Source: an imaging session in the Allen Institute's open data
# When the picture stands still, some inhibitory neurons in visual cortex keep climbing

A pattern that sits unchanged on a screen might be expected to fade from the cortex. In this mouse, two groups of inhibitory neurons in primary visual cortex, together over a quarter of those recorded, did the opposite. One group, commonest near the surface, grew more active on average the longer a grating stayed up, for 25 seconds at least, and fell back when it changed. Another, mostly deeper, signalled which grating was on the screen and was more active after 15 seconds than after one.

The session also contained a natural experiment. The mouse worked almost perfectly for half an hour and then stopped answering the changes, which helped separate what these cells owe to the screen from what they owe to earning and drinking water.

## The circuit and the task

Cortical inhibitory neurons come in several families. Parvalbumin (PV) cells restrain the output of excitatory neurons, and somatostatin (SST) cells inhibit their dendrites. Cells containing vasoactive intestinal peptide (VIP) mainly inhibit SST cells and so can release excitatory neurons. Neurogliaform cells, common near the surface, spread slow inhibition.

This six-month-old male mouse was bred to make the calcium indicator jGCaMP8s in all inhibitory neurons. Family names below are therefore guesses from behaviour and depth. A two-photon microscope followed 675 neurons for an hour, about 11 times a second, in eight planes 400 µm wide and 50 to 303 µm deep. Activity is given as ΔF/F, the percentage by which a cell's fluorescence exceeds its baseline. Differences in it are given in points.

The mouse was head-fixed on a running disc, at the first stage of a change-detection task in which it must earn its water (Garrett et al., 2020). A static grating switched between vertical and horizontal 259 times, with no blank between. Each grating stayed for 4.5 to 57 s, typically 11 s. A lick just after a change earned water and counts as a hit; no lick within a second is a miss. Fourteen changes came with free water and count as neither. Each orientation came in two versions turned 180° from each other, here called twins. Twins presumably differ only in where their light and dark stripes fall.

The mouse already knew the rule. It caught 115 of 118 changes in the first 34 minutes, licking after about 0.3 s, where its spontaneous licking would have caught about 31%. After minute 40 it licked a sixth as often and caught 5 of 100, no better than chance. It had earned about 1.2 ml and was probably sated. It was not drowsy, since its average running speed doubled from 11 to 23 cm/s.

## One cell in eight rises as the grating grows old

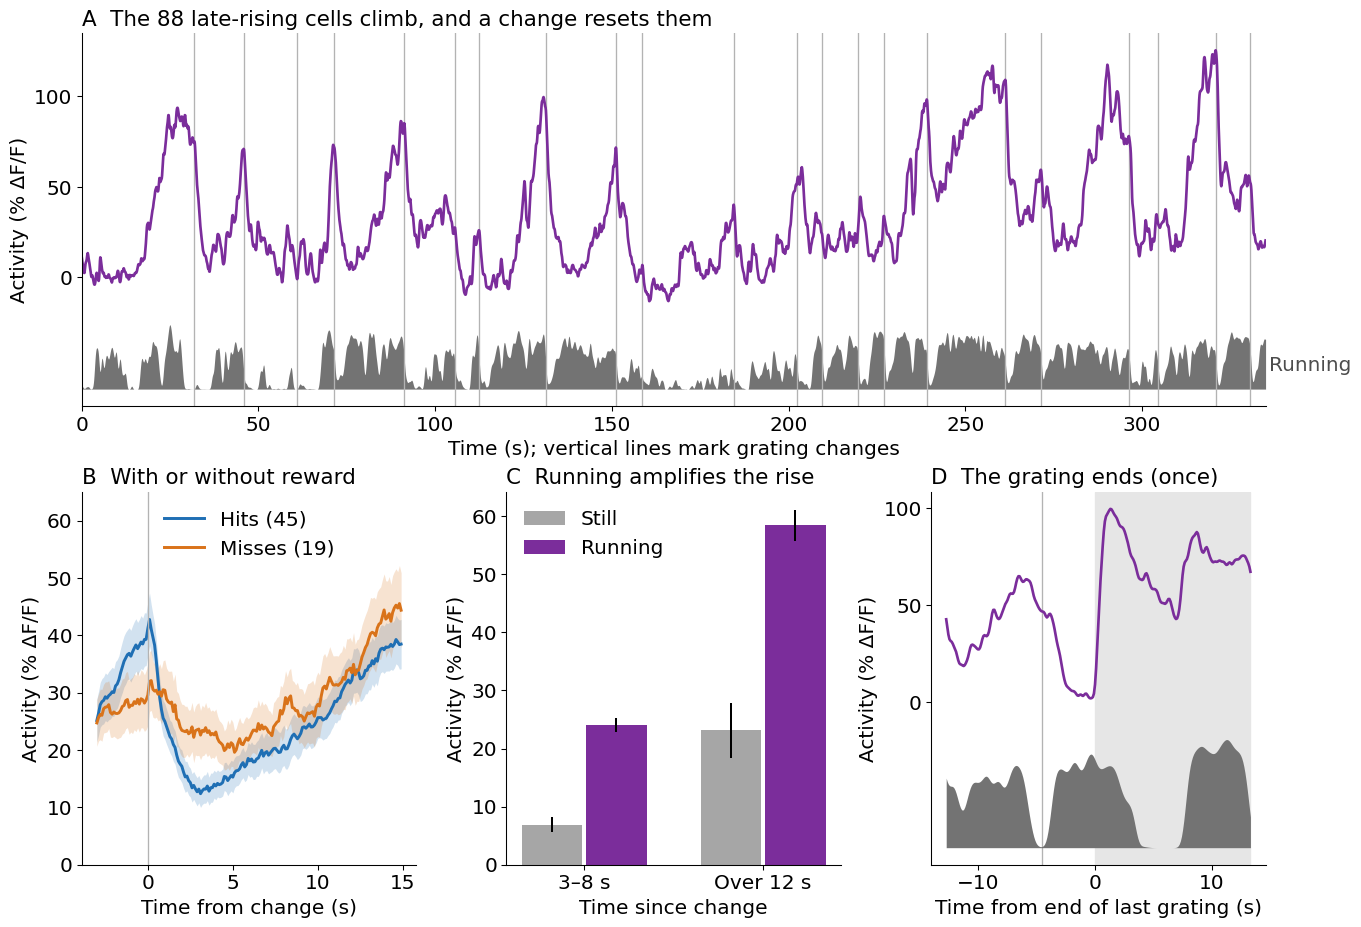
Eighty-eight neurons (13%) grew more active with time since the last change, after allowing for running, licking and slow drift (correlation above 0.2). Only five did the reverse, and none passed when the traces were shifted in time. These late-rising cells made up 21% of neurons in the three planes down to 132 µm and 10% of those below, though the share rose again in the deepest plane. They acted as a group: a typical pair had a correlation of 0.48, against 0.09 among other cells.

Their activity formed an irregular sawtooth (panel A shows a clear stretch). Measured on gratings not used to pick them, the cells averaged 17% at 3–6 s and 37% at 12–15 s. They rose during 54 of the 68 gratings that lasted that long, while average running speed stayed at 14–15 cm/s. During the 29 longest gratings they went on to reach 49% at 22–25 s. Single climbs were steeper than this average and came after a variable delay, typically passing halfway between 10 and 19 s. The rise belonged to the cell bodies. Their uncorrected fluorescence gained 10%, while the surrounding mesh of fibres, the neuropil, gained 1%.

A change reset them. After gratings older than 12 s, a hit took the cells from 55% to 19% within 3–5 s. A miss took them from 53% to 26%, although the mouse got no water and was by then running no slower. They also climbed again after 17 of the 19 misses that were followed by a long grating (panel B). Recovery from drinking thus cannot explain the late rise, and expectation of reward is an unlikely cause. Licking is less cleanly excluded, because early licks tend to prolong a grating. On gratings with no licks at all, the cells had risen only about half the time by 8–11 s, and in seven of eight by 12–15 s. Arousal, which was not measured, could also contribute.

### They may be cells released from suppression

These cells would make a poor clock, because running mattered as much as time (panel C). In a still mouse they went from 7% under a young grating to 23% under an old one. In a running mouse they went from 24% to 58%. Running therefore doubled the rise in points, though not in proportion to the starting level.

The end of the session gave a clue to the mechanism. When the last grating ended, presumably leaving a grey screen, 86 of the 88 cells brightened. The group jumped from 3% to 93% in about a second, with little change in running (panel D). Other neurons gained 25 points, and no grating change ever lifted the group by more than 34. The start of the session gave no mirror image, however. The cells sat near 30% just before the first grating appeared and were still there 3–5 s into it. The single jump therefore only hints that a fresh grating holds these cells down; it could also be a response to the grating vanishing.

Other work points to VIP cells. Like other inhibitory families they are driven by running (Pakan et al., 2016), and they favour weak contrast and are suppressed by strong contrast (Millman et al., 2020). They gain strength during 10 s of a drifting grating while most SST cells weaken (Heintz et al., 2022). Later in this same training programme, VIP cells ramp up between familiar flashed images (Garrett et al., 2020). The present cells show a far slower ramp with no flashing rhythm to anticipate.

My guess is that each new grating recruits inhibition onto these cells, perhaps from SST cells, and that this inhibition wears off over tens of seconds and lets the drive from running through. If they are VIP cells, their rise would in turn loosen inhibition on excitatory neurons as the scene grows stale. One result goes against that identity. Most VIP cells are reported to be excited by reward (Szadai et al., 2022), whereas this group fell after it. It may include neurogliaform or other cells.

## Deeper cells hold the identity of the grating

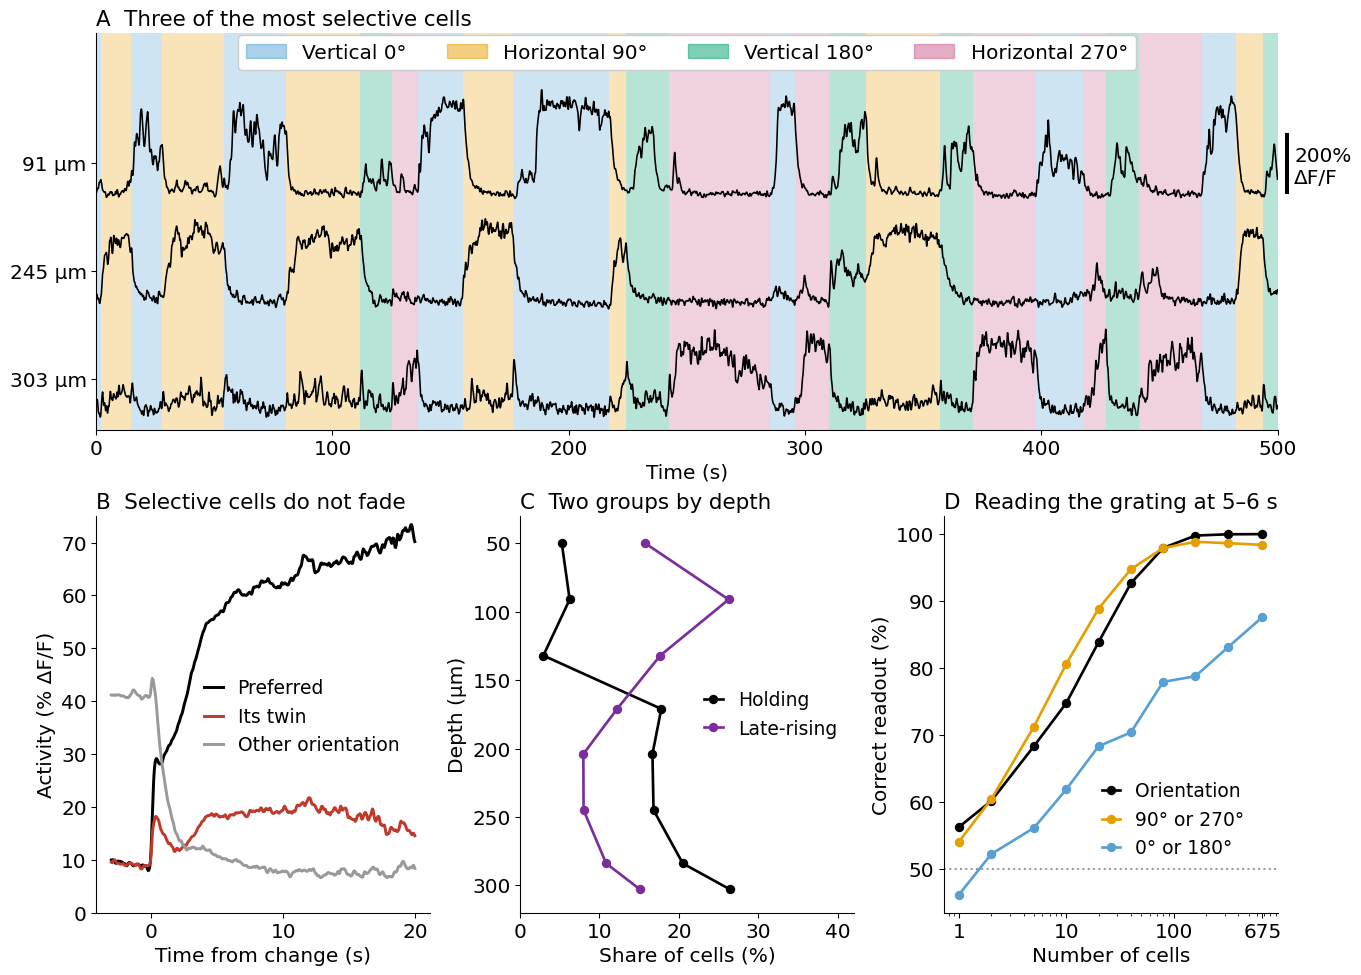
Long after the change, most of the inhibitory population still reflected what was on the screen. At 4–7 s, 490 neurons (73%) distinguished the four gratings, and the count did not fall when running, licking and reward were allowed for. In 100 neurons (15%), the grating explained more than a quarter of the variation from one showing to the next. I call these holding cells. The best of them switched on like lamps and stayed on for half a minute (panel A).

Holding cells made up 19% of neurons from 171 µm down and only 5% above (panel C). The contrast persisted among the cells with the cleanest signals. Their selectivity was their own: the grating explained a median 34% of their variation and 4% of that in the neuropil around them. Only two were also late-rising cells, against 13 expected by chance, although the two definitions partly work against each other.

On showings not used to pick them, holding cells went from 9% before their preferred grating to 29% within about half a second. They reached 58% at 4–7 s and 70% at 15–20 s (panel B; the grey line starts high because the other orientation always followed the favourite or its twin). The level at 4–7 s was the same after hits and misses, 58% and 57%. Their preference took about 1.8 s to reach half its strength and under a second to halve when the grating left.

A calcium signal that simply lagged behind steady firing would rise and fall at the same rate. The slow rise may thus be real sensitisation, as described in PV cells, VIP cells and some SST cells (Heintz et al., 2022). An indicator that brightens disproportionately as calcium accumulates could give the same asymmetry, so the persistence is more certain than the growth.

The pattern across cells was also stable while a grating stayed up. A linear readout of all neurons, trained on activity at 5–6 s, named the grating on 93% of held-out showings, against 26% with shuffled labels. The same readout was right on 41 of 42 showings at 19–20 s. Something must keep supplying these cells with selective input. Sustained responses from the thalamus or local excitatory cells could do so, perhaps refreshed by small eye movements.

### They tell twins apart, mainly horizontal ones

Many inhibitory neurons are thought to pool their neighbours so broadly that fine detail is lost. Yet the twin of a holding cell's preferred grating drove it to only about 19%, much closer to the other orientation (10%) than to the favourite (58%). These cells seem to care where the stripes lie.

The effect was lopsided. In all, 313 neurons (46%) distinguished the two horizontal gratings, but only 107 (16%) distinguished the two vertical ones. Twenty randomly chosen cells told the horizontal twins apart 89% of the time, which was no worse than they told horizontal from vertical (84%). For the vertical twins they managed 68% (panel D). Eighty cells reached 98% on the first two tasks, while all 675 reached only 88% on the vertical twins.

The eyes offer a possible reason. Head-fixed mice move them mainly sideways, in jumps of 10–20° (Meyer et al., 2020). Such a jump slides vertical stripes across a cell's receptive field but leaves horizontal stripes in place. In agreement, the pattern across the deeper cells repeated about half as well between showings of a vertical grating as of a horizontal one (correlation 0.11 against 0.20). No eye or pupil measurements were available, so this remains a prediction.

The deeper neuropil carried a coarse gradient for the horizontal twins. It favoured the same twin around 83% of the cells, but that preference faded across the field and tipped the other way in one corner (correlation with position 0.60). That is expected if broad stripes are laid out on the cortical map of visual space. Cell bodies followed this gradient only weakly (0.18), so location says little about which twin a given neuron prefers.

## The cortex still registers changes that the mouse ignores

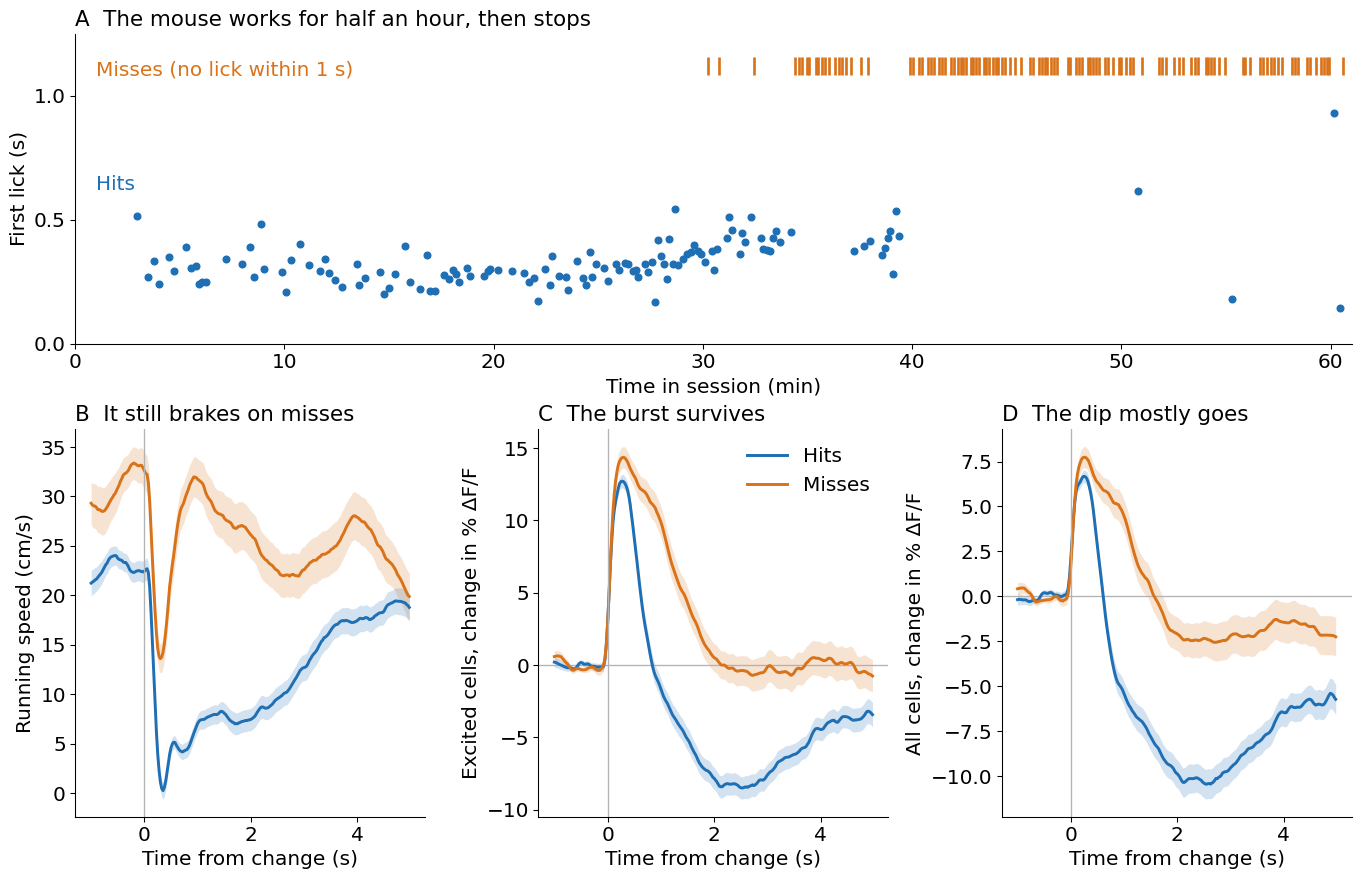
Each change set off a brief burst. In the first half second, 366 neurons (54%) were excited and 62 (9%) were suppressed; none passed the same test at moments without a change. These shares are approximate, because the neuropil flashed too; subtracting all of its light left 42% excited. The burst reached half its peak in roughly 60 ms, long before the lick, and was nearly full size when the mouse stood still. It was broad, with 310 of the 366 cells rising on average for all four gratings. It involved about 60% of cells in the upper three planes, a low of 33% at 204 µm and 85% at 303 µm. Its speed and breadth suggest pooled excitation arriving along the visual pathway.

When the mouse quit (panel A), the burst did not weaken. It averaged 11 points on hits and 13 on misses (panel C), and much the same cells carried it (correlation 0.89). The first quarter second of population activity revealed all 130 hits and 112 of the 115 misses, with 3% false alarms. Twenty random cells told change from no change 80% of the time, and eighty did so 90% of the time.

The mouse's legs showed that it still registered the change. On the 57 misses that found it running, it slowed from 33 to 16 cm/s within about a third of a second and was back to 31 cm/s by one second (panel B). It halved its speed on 60% of these misses, against 20% of comparable moments without a change. This could be a leftover habit of stopping to drink, or an innate reaction to a sudden visual event that need not pass through the cortex. Either way, the misses look like a loss of motivation rather than a failure to see.

### After a hit, most inhibitory neurons grow quieter

What did differ was the aftermath (panel D). Between 1.5 and 3 s after a hit, while the mouse drank, 404 neurons (60%) fell below their earlier level and only 22 (3%) rose above it. After misses, 135 (20%) fell. The average dip was 9.7 points on hits and 1.9 on misses. Slow drift is an unlikely cause, because the gap remained in the middle of the session, when hits and misses alternated in runs (8.2 against 1.5).

The dip resembles a reward signal, but it needed neither water nor a halt in running. When the mouse stood still throughout, activity fell by 8 points after 24 hits and by 6 after 12 misses, and did not fall while the grating stayed the same. The change itself thus seems to lower activity once the burst has passed, perhaps through the same inhibition that may reset the late-rising cells.

Running helps to explain why hits and misses differed. It was a strong and nearly one-way influence here: 303 neurons (45%) correlated with it above 0.2, and just seven below −0.2. The mouse stopped to drink but on average sped up slightly after misses, and that accounted for about half of the gap. Gratings also lasted longer while the mouse was working, leaving activity further to fall. Allowing for both shrank the gap from 7.8 points to 2.3, or to about 4 when time in the session was included too. That remainder could reflect reward, licking or arousal.

## Bright, bushy cells that hardly signal

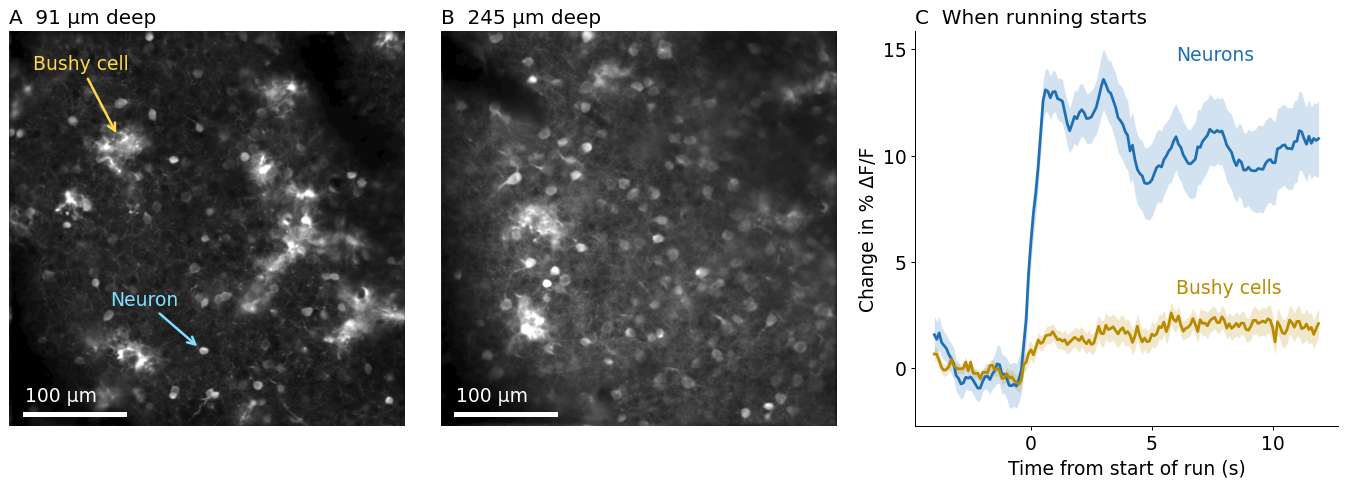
Neurons were not the only labelled cells. Every plane contained bright, bushy patches, covering very roughly a tenth to a fifth of the field (panels A and B). Some wrapped around what appear to be blood vessels. They look like astrocytes, which this genetic strategy is not meant to label.

Their cores were about twice as bright as neurons but fluctuated a fifth as much, 5% against 24%. Across 55 starts of running, neurons gained 11 points and the bushy cells less than 2 (panel C), little enough to be light from nearby neurons. That is surprising for astrocytes, which in visual cortex normally raise their calcium with movement and arousal (Reitman et al., 2023).

One guess is that the label was switched on in a few glial precursors, and that their descendants now hold so much indicator, or so much calcium, that the signal barely moves. Only staining could confirm what they are. They could easily be mistaken for silent interneurons, so cell bodies inside the patches or sharing their flat signal, three in ten of those detected, are left out of the 675. Some quiet neurons probably went with them, which would raise the responsive shares given here.

## What this session adds

In this one mouse, inhibitory neurons under a static picture showed three time courses: a broad burst announcing that something had changed, a selective plateau reporting what was there, and a slow shared climb loosely reflecting how long it had been there. All three survived the animal's loss of interest in water, which suggests that they arise from vision and movement more than from the task. One session cannot show whether training shaped them. The clearest tests would be to identify the late-rising cells by their genes, and to see whether the vertical twins become as distinct as the horizontal ones once eye position is known.

